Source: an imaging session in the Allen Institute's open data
# When visual cortex goes quiet, a thin sheet of cells at its top starts firing

When this mouse stood still, its primary visual cortex kept dropping out. For about a second at a time, three quarters of the recorded neurons reduced their activity together, although a grating still filled the screen. A small set of cells did the opposite. They were nearly silent while the animal ran, and they fired in joint volleys while the rest were down. They made up 15% of the cells at the top of layer 2, and fewer than 1% of those only 39 µm deeper. Partners reappeared at the very bottom of the imaged volume.

An average over layer 2/3 would hide these cells. They suggest that the resting cortex does more than turn its activity down: it briefly hands activity to a different set of neurons at particular depths.

## The circuit and the experiment

Primary visual cortex receives signals from the eye by way of the thalamus, mainly in layer 4, and passes them to layers 2/3 and 5. Layer 1, at the surface, has few cell bodies and carries input from other cortical areas and from higher-order thalamus. Excitatory cells respond to edges of a particular orientation and position. Several kinds of inhibitory cell, together with the animal's arousal, set how strongly they respond.

The mouse was a female of four and a half months whose neurons, excitatory and inhibitory alike, made the calcium indicator jGCaMP8s in a form concentrated in the cell body. Eight planes, from 28 to 311 µm deep, were imaged about 11 times a second through one column 400 µm wide. They held 3,392 neurons. Activity is given as ΔF/F, the percentage rise in a cell's fluorescence above its baseline.

The top plane was sparsely populated, as layer 1 is, and the dense cell layer began at 68 µm. Cell bodies were small at 233 µm, about 10 µm across, and larger at 311 µm, about 13 µm. The deepest plane may therefore reach upper layer 5, although its nominal depth is shallow for that. All layer names here are estimates.

This was the first stage of training on a change-detection task. After five minutes of grey screen, stationary gratings were shown for 30 minutes without gaps. They switched between vertical and horizontal 240 times, every 6 to 12 seconds, and each switch brought a free drop of water. Five more minutes of grey and ten repeats of a 30-second film followed.

The mouse showed no sign of having learned the association. It licked within a second of only 6 changes, where chance would give about 5. Only 22 gratings drew any lick, so most of the water probably went undrunk. It did notice the change or the water delivery, because when running it braked by about 11 cm/s early in the session and by 5 to 7 cm/s later. It ran for 53% of the grating period and stood still for 39%, once for more than three minutes.

The ordinary visual responses were strong. Three quarters of the cells distinguished among the gratings, against 0.1% with trials shuffled. The fraction rose from 54% at the top of the column to 89% at the bottom. Eighty percent responded reproducibly to the film.

## 1. The resting column falls into one-second lulls

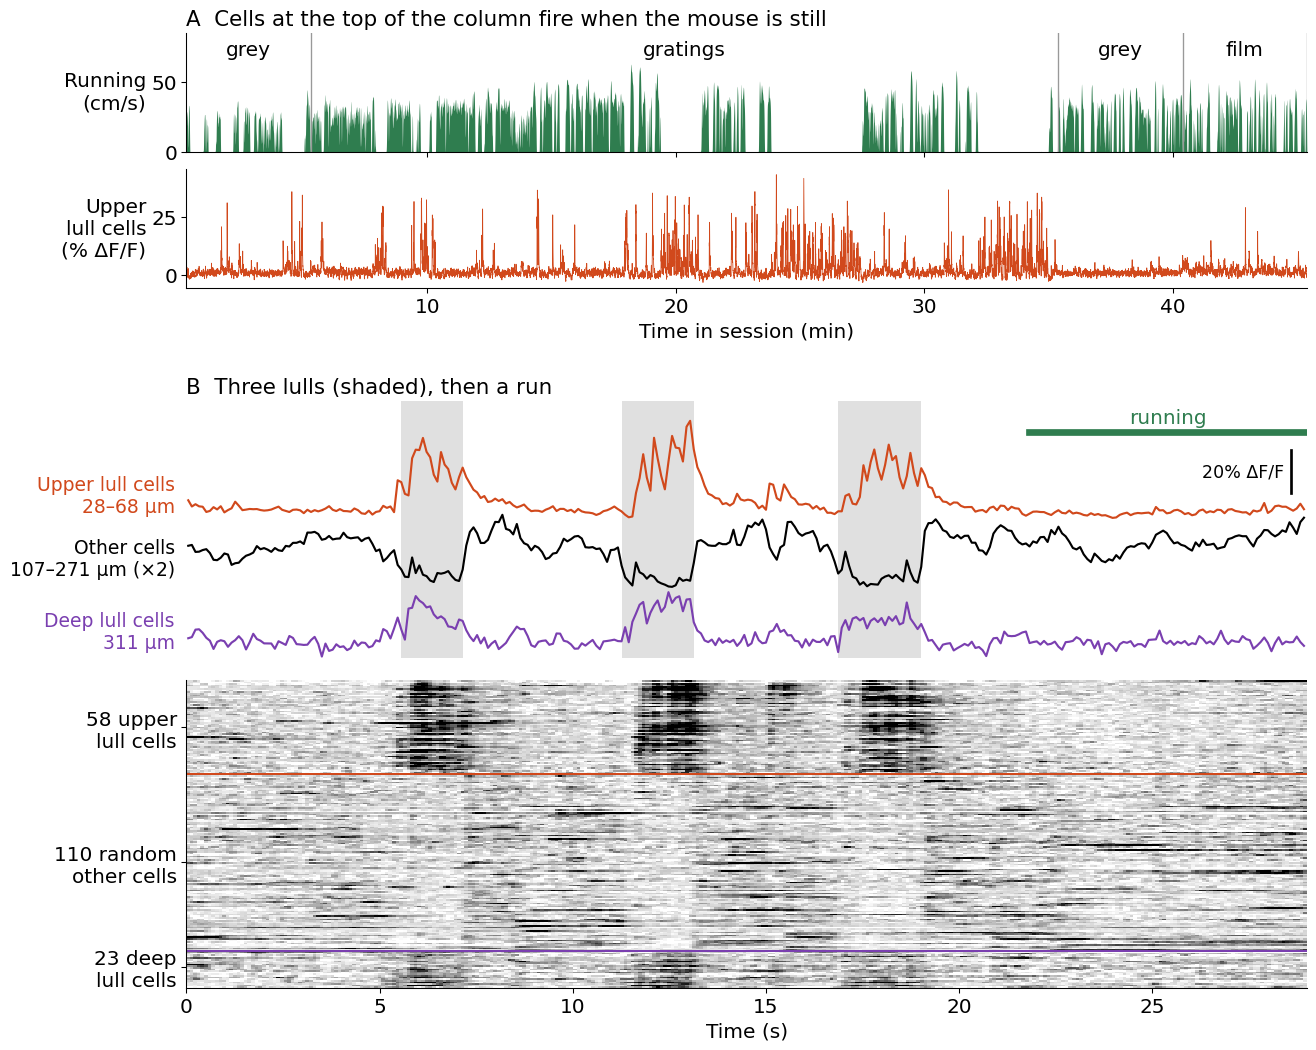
The figure shows the whole session above and half a minute with three long lulls below, where darker marks mean more activity. A lull is a period in which the cells at 271 µm, taken together, fall well below their normal range during running. There were 169. They lasted a median of 0.9 seconds and at most 3 seconds.

Lulls involved every depth, and 75% of all cells were significantly suppressed. Between 107 and 233 µm, in cells that played no part in defining the lulls, mean activity fell from 5.9% to 0.5%. Firing estimated from the calcium signal dropped to about a third.

During the gratings, lulls filled 22% of still time, or 16 to 28% under stricter or looser definitions, and none of nearly 16 minutes of running. That absence is partly built into the definition, but dips below 0.5% at 107–233 µm also filled 11% of still time and only 0.3% of running. Lulls grew with rest, filling 17% of the first 40 seconds after a run and 27% of later time. On the grey screen they filled only 3% of those first 40 seconds, so the stimulus may have favoured them, or the mouse may have been more alert on grey.

Electrode recordings have found frequent epochs of a 3–6 Hz rhythm in the visual cortex of awake, immobile mice. It is strongest in layer 4 and resembles the primate alpha rhythm (Senzai and colleagues, 2019). The lulls are plausibly such epochs seen through a calcium indicator, with the loop between thalamus and cortex switching from steady transmission to bursts and pauses. No electrical signal was recorded here, so this is an inference.

## 2. Cells at two depths fire during the lulls

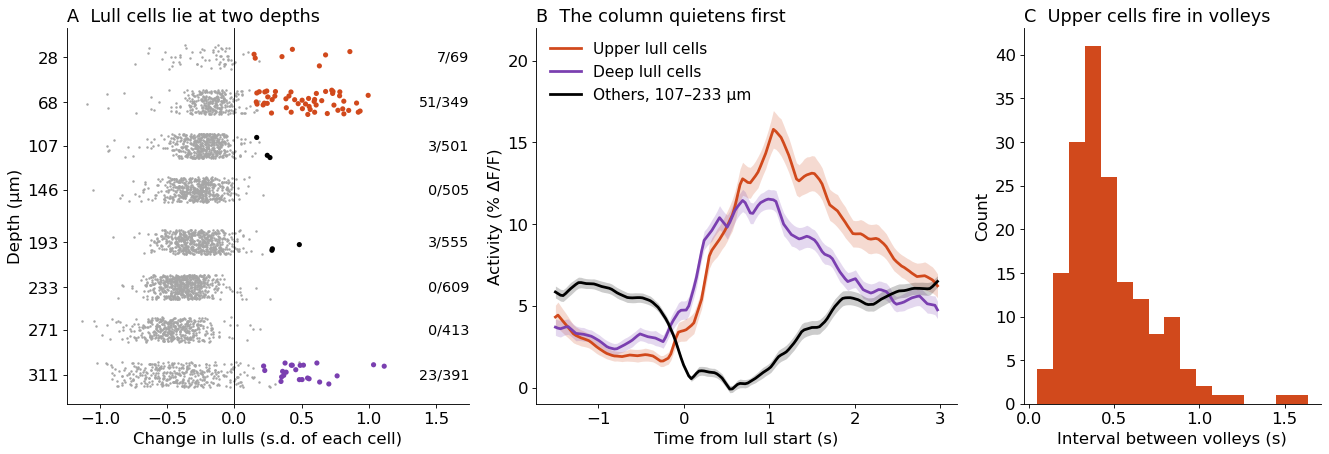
Eighty-seven cells became significantly more active in lulls. These "lull cells" were sharply layered (panel A). They included 7 of 69 cells at 28 µm and 51 of 349 at 68 µm. The five planes from 107 to 271 µm held just 6 among 2,583 cells. At 311 µm they returned, making up 23 of 391.

The 58 upper lull cells averaged 11% ΔF/F in lulls, 3.1% during other still periods and 0.7% during running. Their estimated firing was about 16 times higher in lulls than in running. They were also poor visual cells. Only 28% distinguished the gratings, against 58% of their neighbours, and only 28% followed the film, against 54%. The 23 deep lull cells were less specialised. They reached 10% in lulls but kept 2.6% during running, and 74% of them distinguished the gratings.

Membership was stable. Of the 61 cells that rose most strongly in the first half of the resting time, all rose again in the second half. Lulls outside the grating period also raised the activity of 52 of the 58 upper cells.

Cells that brighten when everything else dims could be an artefact of subtracting background light, but these cells brightened in their uncorrected fluorescence. Nor were they inverted ghosts of the plane imaged at the same instant: at 68 µm, their median correlation with the nearest cell in that plane was −0.06. Brain movement is also unlikely. The wheel was still, the signals had the fast rise and slower decay of calcium transients, and the lull cells lay scattered among neighbours that dimmed.

Their identity is unknown. Senzai and colleagues found rare neurons that fire during the silent phases of sleep, but those lay in layer 6, far below these. The upper cells could be a distinct class of pyramidal cell at the border of layers 1 and 2, or they could be inhibitory. One guess is that they share an input with the deep group. Higher-order thalamus, which is generally described as targeting layer 1 and upper layer 5, would fit both depths.

## 3. Lull cells act as one group, and follow the silence

At rest, pairs of upper lull cells had a median correlation of 0.33, against 0.05 for other cells at 68 µm. The coupling spanned the column, weakening only from 0.39 for cells less than 75 µm apart to 0.27 beyond 250 µm. During running it fell to 0.06. A typical long lull recruited about two thirds of the upper group. The summed activities of the upper and deep groups correlated at 0.78 at rest, across some 240 µm of suppressed cortex.

Within a lull, the upper cells fired in volleys a median of 0.40 seconds apart (panel C). That is about 2.5 per second, somewhat slower than the published rhythm, and the spacing was only loosely regular. Imaging at this speed could miss weak cycles. Of 423 volleys, 72% fell in or immediately beside a lull, and only 3 occurred during running.

The order of events argues against the idea that lull cells shut the column down. In 81 longer lulls, the middle of the column reached the halfway point of its fall first (panel B). The deep lull cells reached half of their rise 0.27 seconds later, and the upper cells 0.52 seconds later, with a 95% range of 0.37 to 0.70. Across all resting fluctuations the delays were shorter, 0.1 to 0.2 seconds, but lull cells still followed. Perhaps the lull removes the inhibition that normally holds them down, and a shared, pulsing input then fires them together. They could still help to prolong a lull or to end it.

## 4. Lulls more than halve the visual signal

Among cells strongly tuned to a horizontal grating, the preferred grating raised activity above the vertical ones by 29 percentage points during running. The difference was 24 points during ordinary stillness and 10 during lulls. Lulls cut the signal more deeply than stopping did, but they filled too little time to explain most of its average loss at rest.

Mean activity across the column was 5.6% in running and 4.3% at rest. Setting lulls aside, which by definition removes the lowest moments, brought the resting figure to 5.5%. That near match hid opposing effects: running excited 17% of cells and suppressed 32%. The excited fraction rose from 11% at 68–146 µm to 30% at 311 µm, and the two deepest planes were 30 to 50% more active in running even with lulls excluded.

Some stimulus information survived the lulls. Single imaging frames within them identified which of the two horizontal gratings was showing 90% of the time, against 97% in ordinary stillness. Lingering calcium may help, but estimated firing alone still gave 71%. A new stimulus also broke through. Of 17 lulls in progress when the grating changed, 16 were over 0.3 seconds later, whereas about 45% end over a comparable interval without a change. A lull therefore appears to turn down the signal about an unchanging scene while leaving the circuit open to something new. Whether the mouse sees less at these moments is unknown.

## 5. A change brings a burst, a trough and a slow climb

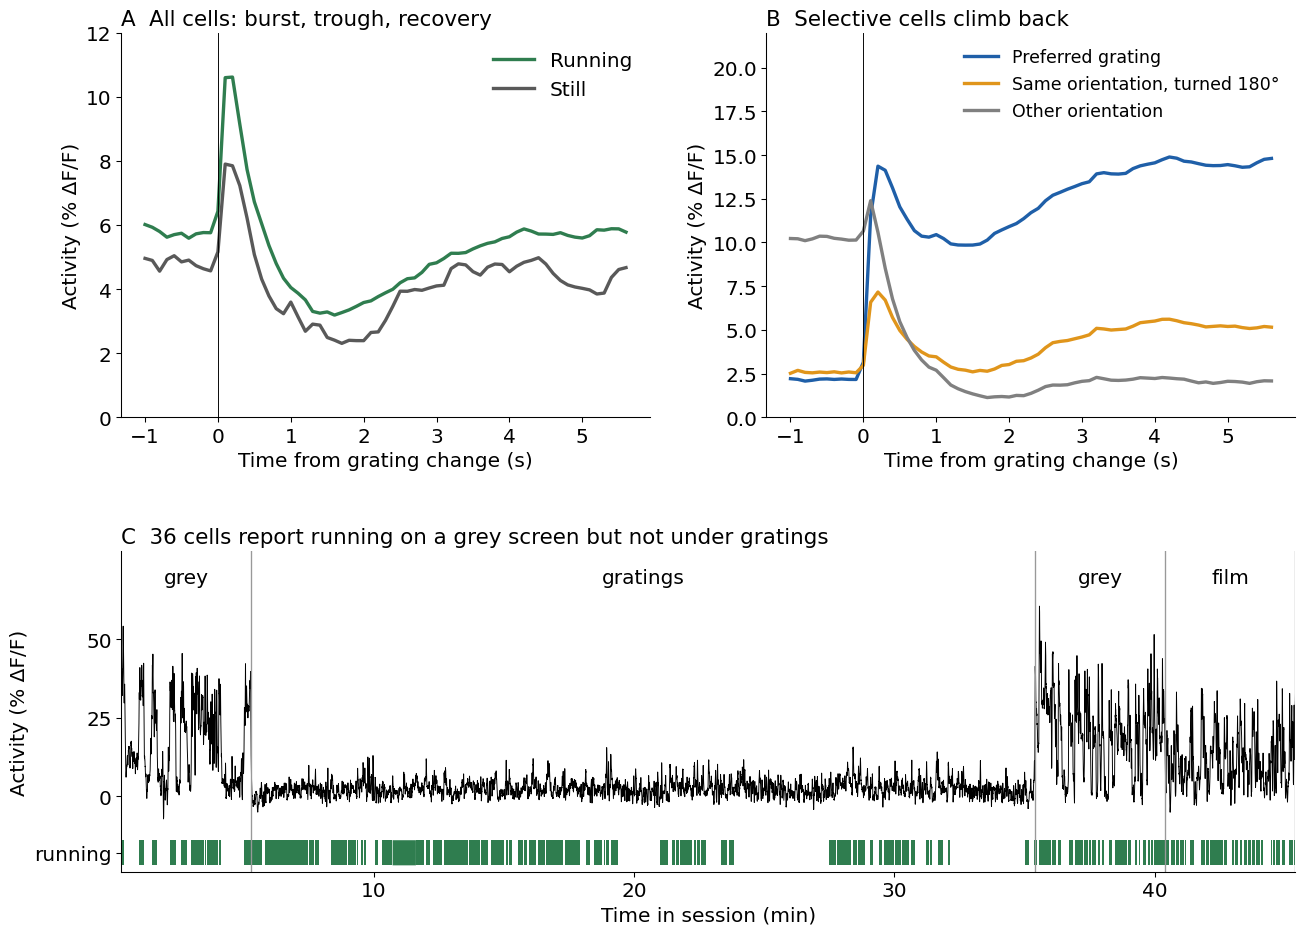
Each change set off a burst that reached half its height in 50 to 80 ms, earliest at 193 µm. This was before the water arrived, at about 140 ms. In the running mouse, mean activity jumped from 5.8% to 10.6%. It then sank to 3.5% between one and two seconds, and regained its old level by about four seconds (panel A). Estimated firing dipped less, by about a fifth.

The trough was more than the fading of cells that liked the old grating. Cells that preferred the new one also sagged, from 14.2% to 10.2%, and then climbed back to 14.5% while the screen stayed the same (panel B). Their estimated firing climbed too, though to less than half of the opening burst. Between the trough and the fifth second, 43% of all cells rose significantly and only 6% fell.

The trough appeared in the still mouse too, so braking does not explain it. At rest it doubled the chance of a lull, from 21% before a change to 42% around two seconds after. The upper lull cells showed no significant extra activity afterwards, however, so some of these dips were probably only deep troughs.

Heintz and colleagues (2022) found that many cells in this area gain sensitivity during a sustained drifting grating, depending on the balance of inhibition from parvalbumin and somatostatin interneurons. A similar process would fit here, with the burst recruiting inhibition that relaxes over about three seconds. Because water accompanied every change, an effect of its delivery cannot be excluded.

## 6. Gratings switch off cells that track running or rest

Thirty-six cells, about 1% of the total, were much more active when the mouse ran on either grey screen than when it ran under any grating (panel C). They were spread over all depths, and none was a lull cell. On grey they averaged 27% during running and 5% at rest. Under gratings they averaged 3% in both states. A looser set of 107 cells, picked using only the first half of the session, showed a weaker form of the pattern in the second half: during running, 19% on grey and 6% under gratings.

When the last grating disappeared, just after the mouse had begun to run, the 36 rose from 4% to 51% within 0.4 seconds. In that single event, 30 minutes of suppression lifted almost at once. The film suppressed them only partly, leaving 15% during running.

The same comparison made at rest picked out 16 different cells with the opposite preference. On grey they averaged 30% at rest and 5% during running, and gratings cut their resting activity to 7%. Gratings thus suppressed cells tied to either state.

Interneurons that express the peptide VIP are known to be driven by locomotion and suppressed by high contrast (Millman and colleagues, 2020). Some of the 36 may be VIP cells, held down by the somatostatin cells that large gratings recruit. Excitatory cells can behave similarly, so the label is a guess.

## 7. A fixed vertical grating gives a moving pattern of activity

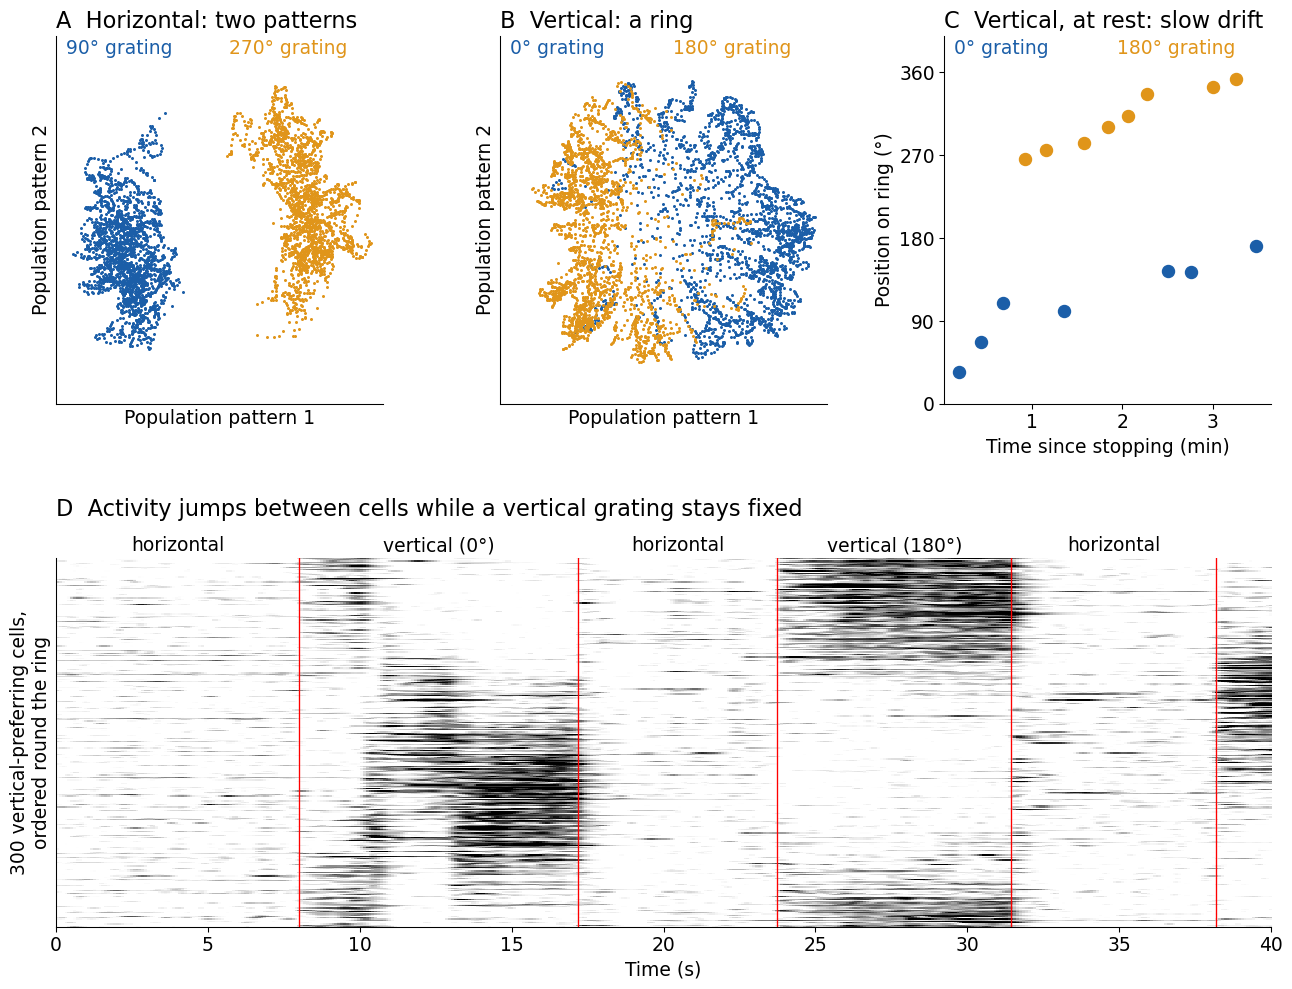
Each orientation came in two versions, rotated 180° from each other. For a stationary grating, that should change only where the light and dark stripes fall. The two horizontal versions drove separate patterns of activity, which identified the version on all 119 trials tested. In panels A and B, each dot is one moment of running, placed according to the two main patterns of activity among cells that prefer that orientation.

The 984 cells that preferred vertical stripes behaved differently. Their joint activity ranged around a ring, and it could jump from one set of cells to another with no change on the screen (panel D). It crossed between opposite sides during 26 of 119 vertical presentations, nearly always ones in which the mouse moved, and during none of 119 horizontal ones. The upper and lower halves of the column agreed on the position around the ring to within a median of 7°, where chance is about 90°.

The likely cause is eye movement. Head-fixed mice make about 97% of their saccades within 45° of horizontal (King and colleagues, 2023). A sideways glance slides vertical stripes across a cell's receptive field but leaves horizontal stripes effectively in place. Since stripes repeat, the possible positions form a circle.

Eye position was not available, but the idea makes a prediction. If the eyes rest, the same vertical grating should return the cells to the same place on the ring after an intervening horizontal one. The other version should send them to the opposite side. In the still mouse, the median shift was 23° in 15 cases of the first kind and 152° in 18 of the second. A circuit that wandered at random, or merely resumed its last state, would not do this.

Over minutes, the resting position did move. During the longest pause it crept about 135° round the ring, with the two versions staying opposite each other (panel C), as a slow drift of gaze would predict. In other pauses it lay elsewhere. A readout fitted to running trials accordingly named the correct vertical version on only 10 of 39 still trials, mostly from three long pauses, against 32 of 38 for horizontal gratings. Much of what looks like shared noise in these cells is probably an accurate report of the image on the retina.

## What this column shows

Two kinds of shared variability ran through the same neurons. One was specific to vertical stripes and probably came from the eyes. The other came with rest, suppressed most of the column, and recruited a small group of cells at its upper and lower edges. Both were present before the animal had learned the task, so later changes attributed to learning could partly reflect how often it rests or where it looks.

This is one column in one mouse on one day. Without pupil or electrical recordings, quiet waking cannot be separated from drowsiness. The firmest observation is anatomical: the neurons that fired during lulls were almost confined to two depths, and were a minority even there. Identifying them molecularly, and finding where their axons go, would show what the resting cortex is sending out during those seconds.

